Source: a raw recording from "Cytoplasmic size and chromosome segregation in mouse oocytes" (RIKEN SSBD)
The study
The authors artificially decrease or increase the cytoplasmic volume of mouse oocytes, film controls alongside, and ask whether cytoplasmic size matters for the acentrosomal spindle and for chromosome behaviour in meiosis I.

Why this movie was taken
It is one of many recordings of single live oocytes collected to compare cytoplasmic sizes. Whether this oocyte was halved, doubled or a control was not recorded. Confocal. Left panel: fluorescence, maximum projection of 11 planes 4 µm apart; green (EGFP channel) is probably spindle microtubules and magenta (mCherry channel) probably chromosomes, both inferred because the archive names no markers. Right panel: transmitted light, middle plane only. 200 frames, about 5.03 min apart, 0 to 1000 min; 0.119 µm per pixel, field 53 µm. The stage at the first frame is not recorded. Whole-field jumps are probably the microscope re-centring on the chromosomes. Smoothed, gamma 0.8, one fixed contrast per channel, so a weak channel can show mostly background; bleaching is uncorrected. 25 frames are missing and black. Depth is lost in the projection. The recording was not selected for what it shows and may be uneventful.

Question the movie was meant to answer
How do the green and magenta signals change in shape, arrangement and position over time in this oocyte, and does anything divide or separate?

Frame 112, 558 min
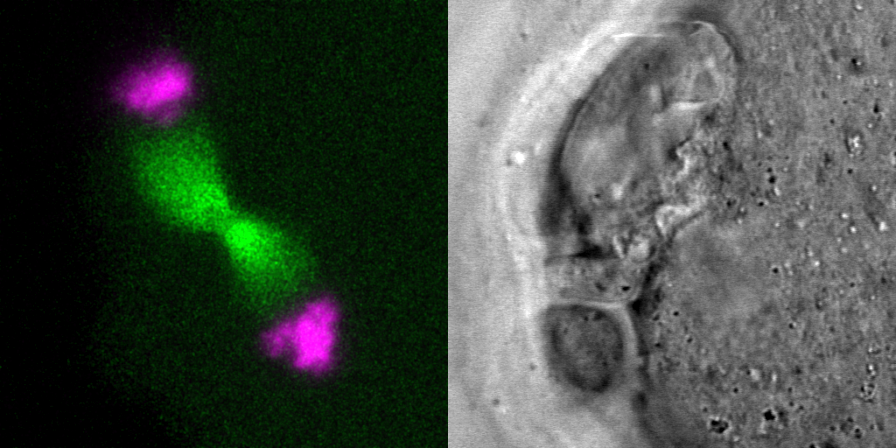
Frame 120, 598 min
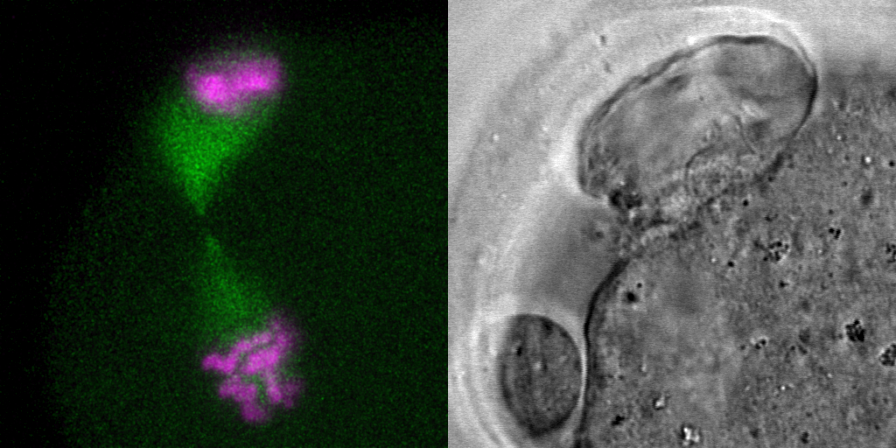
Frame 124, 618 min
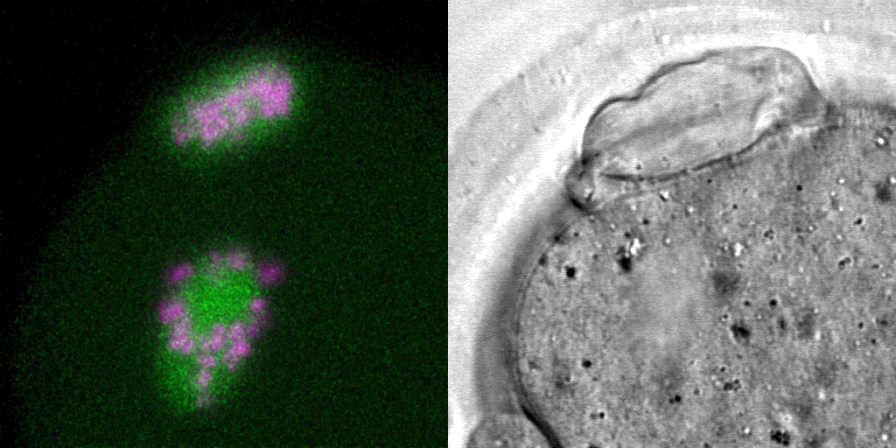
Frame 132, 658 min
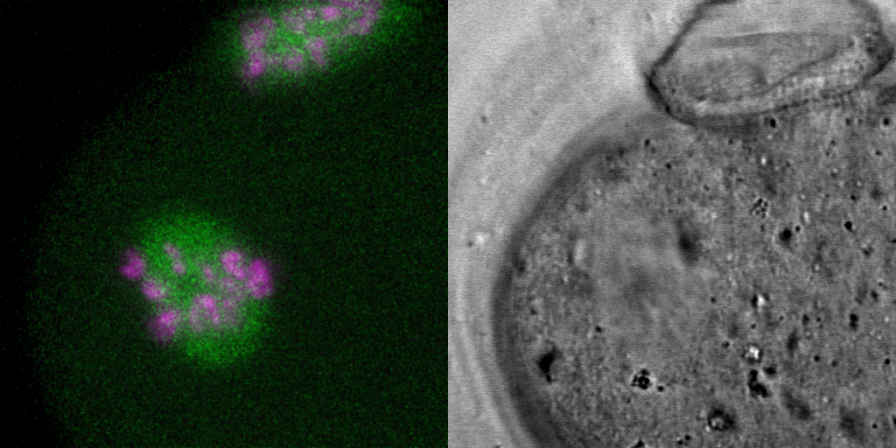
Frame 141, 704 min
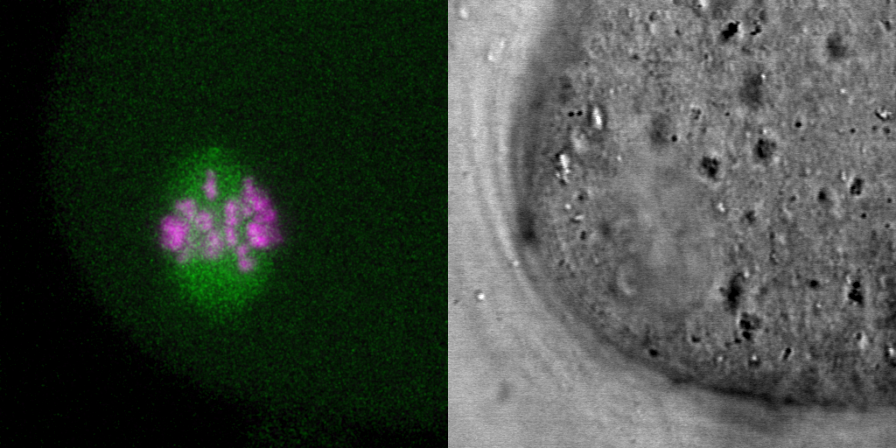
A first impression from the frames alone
Polar-body chromosomes re-individualize and arrange around a microtubule core alongside the oocyte's meiosis II spindle. Seen: after the central spindle is gone, the polar-body chromosomes go from a blurred plate (598 min) to separate bodies within microtubule signal (618 min), then to an elongated ring around a microtubule core (653 min). No clear poles form while they are in view. Inference: the polar body probably has enough CDK1 activity, tubulin and chromosome-driven nucleation to begin a meiosis II-like spindle, either on its own or through an open cytoplasmic bridge. A small compartment that starts assembly on the same schedule is an unplanned test of the study's size question within one cell: a similar number of chromosomes in far less cytoplasm. The notes say siblings show this too, so it is not unique to this oocyte.

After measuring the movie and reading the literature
First polar body gathers microtubules around separating chromosomes
In all three mouse egg cells with an ordinary first polar body that were examined, the chromosomes cast off into that small cell stayed condensed, came apart into separate bodies and sat within microtubule signal, much as the egg's own chromosomes did; whether this is a working new spindle was not tested.

First, what is missing. Whether the polar body builds new microtubules, has high CDK1 activity or acts without help from the oocyte was not tested and cannot be tested in these movies. What follows is what is seen.

When a mouse oocyte finishes meiosis I it goes straight into meiosis II. In the main movie the chromosomes cast into the first polar body form a compact plate until about f117, with one or two resolvable bodies. From f123 they open into 9-17 bodies, and their outline grows about fourfold by f135, when it touches the image edge. Green signal first lies beside the plate as the remaining half-spindle, then centres on the chromosomes and ends as a core inside a chromosome shell. It rises from 13 to 76 units and then falls to 56. No poles are seen.

Chromosome separation within microtubule signal occurs in three of three ordinary polar bodies (main, L30, L45). L27 shows it in two small compartments that later fuse. There is no negative case. Only L30, a fused double oocyte by its two germinal vesicles, is followed for hours: about five hours after the green rise its polar body still holds condensed chromosomes in a rough plate-like band with strays, partly outside the field. That speaks there against prompt decondensation, one of the reader's refuters. The other, remnant microtubules only, is disfavoured but open: a half-spindle-like wedge persists at f107-109 in L30, the green rise coincides with collapse of the half-spindle in all three, and green declines by 25% (main) and 38% (L30) after its peak.

'The same schedule' holds loosely. Polar-body chromosomes lag by nine frames (about 45 minutes) in L30 by two measures, and by two frames or fewer in L45. In the main movie the lag is nine frames by texture but only one or two by outline area, and projection of a tilted plate could produce the texture result. Projection could also produce the ring-like look. It does not readily produce separation, growth and re-centring together.

The best explanation is an M-phase polar body whose chromosomes organise an incomplete meiosis II-like array. The proposed test of cytoplasmic size fails: treatments are unrecorded, volume could not be measured in the main movie, and in L30 chromosome number is doubled too.

The abstract does not mention polar bodies; the paper was not reachable. The nearest work opened reports mouse first polar bodies that divided after CDK1 inhibition at metaphase II, and pig polar-body chromosomes can complete meiosis II in oocyte cytoplasm. What remains is the live side-by-side view in three polar bodies: useful, largely expected.

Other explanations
R1. Reorganised half-spindle remnant only (about 17%). For: overlap in time, the L30 wedge, declining green. Against: re-centring into a core within a shell (main), and about 5 h persistence with rearrangement (L30 only). Without turnover data it stays open.
R2. Driven through an open cytoplasmic bridge and not by the PB alone. This concerns the cause and can be true together with the best explanation; it cannot be tested here. For: the midzone strand is visible to about f120 in main and f107-109 in L30; in L27 the two compartments fuse at about f160, so their neck was probably unsealed. Against: most chromosome spreading follows loss of the visible strand, but a thin bridge would not be seen. Cytosolic green was uninformative.
R3. Focus, rotation or projection (about 3% for the whole observation). For the details it matters more: the ring-like look, the texture timing in main and the peak counts can all change with orientation in a projection.
R4. Dying chromatin breaking up: not supported in L30, where bodies remain discrete and organised about 5 h on; not excluded later, or in main and L45, whose PBs leave view.
R5. Cytoplasmic size sets PB timing or quality: not tested. Treatments are unrecorded and the main PB volume is not measurable. The one clear lag is in the fused double oocyte, whose PB has twice the chromosomes, so size and chromosome number are confounded.

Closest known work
Nearest opened: PMC4418673. Mouse oocytes given a CDK1 inhibitor at metaphase II show three polar bodies, and the first had itself divided into PB1 and PB3. Same: this implies that a first polar body can carry a working division apparatus. Differs: fixed, drug-treated; assembly inside the PB was not filmed. Left as new: live side-by-side views of PB and oocyte in untreated-for-CDK1 cells, in 3 ordinary PBs, with relative timing.
PMC3849472 (opened): pig first-polar-body chromosomes complete the second division inside enucleated MII oocytes; its text says polar-body chromosomes degenerate quickly. Differs: oocyte cytoplasm, other species.
PMC7253481 (opened): same laboratory, same type of imaging, the oocyte's own MII spindle only in the passages read.
PMC3179692 (opened): says polar bodies are destined for degeneration. PMC3256179 (opened): equal first divisions; passages read do not describe two MII spindles. PMC6168559 (opened): no match.
Memory leads, not checked: mouse PB1 used for offspring, PB1 division in Mos-deficient oocytes, PB1 genome transfer.

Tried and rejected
- My first draft claimed a 45 min PB lag in two of three movies. Rejected: in main the lag is 9 frames by texture but 1-2 by hull doubling, so only L30 is clear.
- Cytosolic green as a bridge test: shells leave the PB within 5-7 µm and spindle glow contaminates them; L30 changes with time.
- Total green per compartment: maximum projections are not volumetric.
- L27 as a clean replicate: both sets sit in small compartments that later fuse.
- PB-to-oocyte volume in main: PB flattened and folded, oocyte exceeds the field, drawn circle did not fit.
- First segmentation split off stray oocyte chromosomes; areas under 1500 px were then excluded.
- Two last literature queries were refused for lack of searches, so prior art is incompletely searched.

